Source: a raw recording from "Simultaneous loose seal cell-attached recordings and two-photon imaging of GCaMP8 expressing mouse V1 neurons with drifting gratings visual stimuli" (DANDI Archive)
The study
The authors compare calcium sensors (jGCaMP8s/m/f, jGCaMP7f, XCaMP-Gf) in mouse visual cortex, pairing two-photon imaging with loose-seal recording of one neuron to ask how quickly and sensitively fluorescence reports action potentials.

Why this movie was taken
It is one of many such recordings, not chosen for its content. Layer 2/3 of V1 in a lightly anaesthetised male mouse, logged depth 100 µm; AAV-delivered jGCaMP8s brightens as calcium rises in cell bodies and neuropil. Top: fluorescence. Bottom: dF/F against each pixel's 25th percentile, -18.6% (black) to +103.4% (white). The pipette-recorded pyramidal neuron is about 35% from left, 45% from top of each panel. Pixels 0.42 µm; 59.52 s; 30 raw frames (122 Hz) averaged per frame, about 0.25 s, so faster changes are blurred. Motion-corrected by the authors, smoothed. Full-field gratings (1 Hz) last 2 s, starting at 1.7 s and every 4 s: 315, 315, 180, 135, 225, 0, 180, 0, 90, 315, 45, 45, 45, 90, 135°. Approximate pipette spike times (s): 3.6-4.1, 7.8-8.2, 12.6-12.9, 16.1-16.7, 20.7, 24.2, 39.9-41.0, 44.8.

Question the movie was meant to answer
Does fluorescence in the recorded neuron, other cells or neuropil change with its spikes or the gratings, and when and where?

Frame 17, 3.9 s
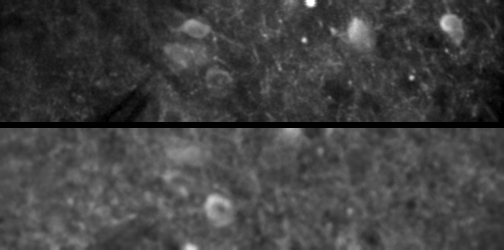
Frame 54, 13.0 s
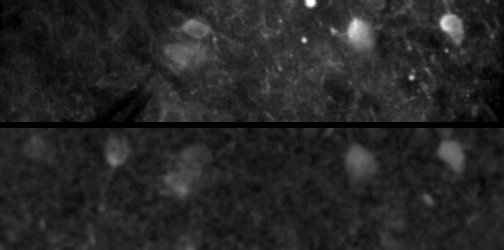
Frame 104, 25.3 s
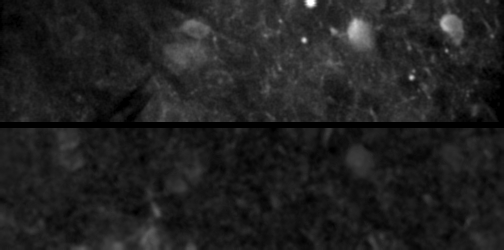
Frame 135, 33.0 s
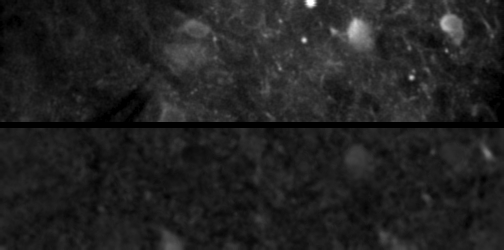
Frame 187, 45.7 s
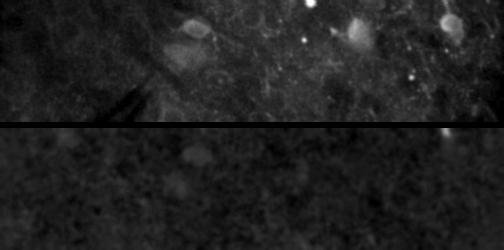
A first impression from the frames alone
One knot of a branching process is active alone many times, while the whole fork lights only after two gratings end. The same forked process (oblique trunk, side arm, lower limb) is bright at 20.2 s and 32.2 s, each about 0.5 s after a grating ends (225° and 0°). A compact spot on its lower limb is bright without the fork at 4.9, 10.1, 13.0, 23.6, 33.9, 35.7, 39.1 and 40.6 s, across several directions and in pauses. During the 45° gratings (47.5 and 50.9 s) this spot is darker than the neuropil, and it is not seen bright in the sampled frames after 40.6 s. This would fit a dendrite with two event types: local segment events and whole-branch events, the latter probably backpropagating spikes or dendritic spikes during the post-offset surge. The spot could instead be a separate bouton or a process crossing the plane. The forked process and this dissociation are not described in the notes. The darkness at 45° may only mean the spot stays flat while neuropil rises.

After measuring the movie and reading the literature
A bright knot often fires without its fork
In one recording of mouse visual cortex, a spot about 3 micrometres long brightened alone in 14 of its 24 events and joined 7 of 10 flashes of a fork-shaped process it seems to lie on, but nothing here shows that spot and fork belong to one cell.

What cannot be tested comes first: whether knot and fork are one cell, and what drives either, needs a fill, a z-stack or the 122 Hz data. Everything below concerns one structure in one movie.

The knot is real. It brightens at 24 onsets, 14 of them with throat and side arm at baseline while a short stretch just below it rises slightly; other thresholds give 11-26 solo of 19-37. Registration error is at most 0.05 px and constant specks barely change. It is not silenced by 45° gratings or after 40.6 s: it brightens at 46.0, 51.65 and 55.6 s. Its darkness at 45° is a flat trace under rising neuropil.

The fork lights ten times, not twice. Eight of ten events cluster around grating end, in 7 of 14 completed offsets and in none of three at 45°. I chose that window after seeing the data, and 39% of all field events fall in it too; against that rate 8 of 10 is only modestly unusual (p=0.011).

Knot and fork are linked, but less tightly than my first count said. That count used one knot onset twice. Matched one to one, 7 of 10 fork events have a knot onset within a frame, against 3.4 expected (p=0.01; 0 to 0.09 across thresholds). In the same frame it is 3 of 10 (p=0.10). The knot was still the most strongly coupled of 65 field seeds apart from the fork's own, although a seed 40 µm away was coupled too.

Several measurements speak against one branch. At 10.8 s, and in the first frame of the 12 s event, the fork is bright without the knot. Knot size is unrelated to fork size (rho 0.15, n=10), and the knot is no brighter with the fork than alone. In two clear frames the side arm heads for another spot, though the average of seven other fork frames favours neither route. Overlapping neurites with shared drive (about 55%) therefore edge ahead of one dendrite with local and branch-wide events (about 30%). The latter has the coupling and the alignment in its favour. Backpropagating spikes are untested: no parent soma was found, and 4 of 10 fork events have no recorded-cell spike within 3.8 s, though two lie within 0.2 s of one.

Single-plane imaging could have made this picture by superimposing or cutting neurites, and 0.25 s averaging hides event order.

The nested-pair test found nothing like it in three other movies, a weak absence. The passages read in the source paper analyse somata and neuropil. The nearest paper opened, PMC6974354, found branch-specific events in under 3% of transients in identified layer 5 cells. What is left is one unidentified candidate of a known kind.

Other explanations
(1) One dendrite with local events at the knot plus branch-wide events (reader's reading), about 30%. FOR: 7 of 10 coupling, p=0.01, specific among nearby seeds; collinear limb. AGAINST: 2 fork events begin without the knot; knot leads by one frame in 4 of 10 and lags by one in 1 of 10 (two of these share one onset); amplitudes unrelated; side-arm junction uncertain. Needs branch-specific failure of the broad event. Not tested: morphology, parent soma.
(2) A spine or large bouton on or beside the fork, about 10%. FOR: compact solo signal. AGAINST: about 3.4 µm with a tail is large for a spine, although smoothing adds to it.
(3) Focus shift or motion, <3%: registration ≤0.05 px, specks stable to 3-6%; one speck correlates 0.35 with the knot, a small effect beside 16-62% events.
(4) Neuropil or display scaling, <2% for the bright events: other fork parts stay at baseline in solo events. It does explain the 'darkness' at 45°: the trace is flat while neuropil rises.
(5) Recorded cell's dendrite, unlikely: 4 of 10 fork events (28.0, 31.7, 32.2, 55.6 s) have no pipette spike within 3.8 s, although 16.2 and 40.1 s lie within 0.2 s of spikes. No visible soma correlates with the fork above 0.17.

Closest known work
Nearest opened: PMC6974354 (passages): V1 layer 5 tuft, awake. Same - branch-wide versus branch-specific calcium events. Differs - sparse identified neurons; branch-specific events <3% of transients, against 14 of 24 solo here, and it warns that imaging constraints can make signals look local. It cites Smith 2013, Palmer 2014, Cichon & Gan 2015 (not opened).
PMC8979587 (passages): L2/3 pyramidal cells; same - neighbouring branches can differ in calcium to backpropagating spikes; differs - identified cells, recordings, glutamate uncaging.
PMC6664352 (passages): review; same - isolated spine signals versus joint spine-shaft events, the latter put down to backpropagating or dendritic spikes; differs - identified compartments.
PMC13475495 (passages): CA3 in vivo, global and compartmentalised dendritic calcium events; says local ones are relatively rare in pyramidal cells.
PMC5519560 (abstract only): V1 layer 2/3 neuropil responses to gratings.
Left as new: only this unidentified case, with fork flashes clustered at grating end.

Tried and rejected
Motion, focus, repeated frames, saturation. Spillover from throat into knot: rejected, throat at 23-32% leaves the knot at 5-14%. Shared stimulus timing alone: unlikely by trial permutation (p=0.01, range 0-0.09) and by field seeds, but drive shared within single trials is not excluded. My first coupling figure (8 of 10, 0 of 5,000 shuffles) counted one knot onset twice and is withdrawn for 7 of 10. Footprint-size classifier failed its positive control and was replaced. Upper trunk dropped as a fork readout because it follows neuropil (r 0.63). Side arm also rises with another spot at 5.4 and 8.1-8.4 s, so it is not a pure fork signal.
Processing: averaging 30 raw frames (0.25 s) cannot create solo events in one place but hides order, so a lead or lag of one frame is not an order of causes and joint events may be successive. A single focal plane can superimpose neurites and can cut a branch into apparent pieces; this could have produced the 'fork' and the 'knot'. Smoothing widens the knot. The one-minute excerpt is about 37% of the recording, so the absence of other event types is not informative.

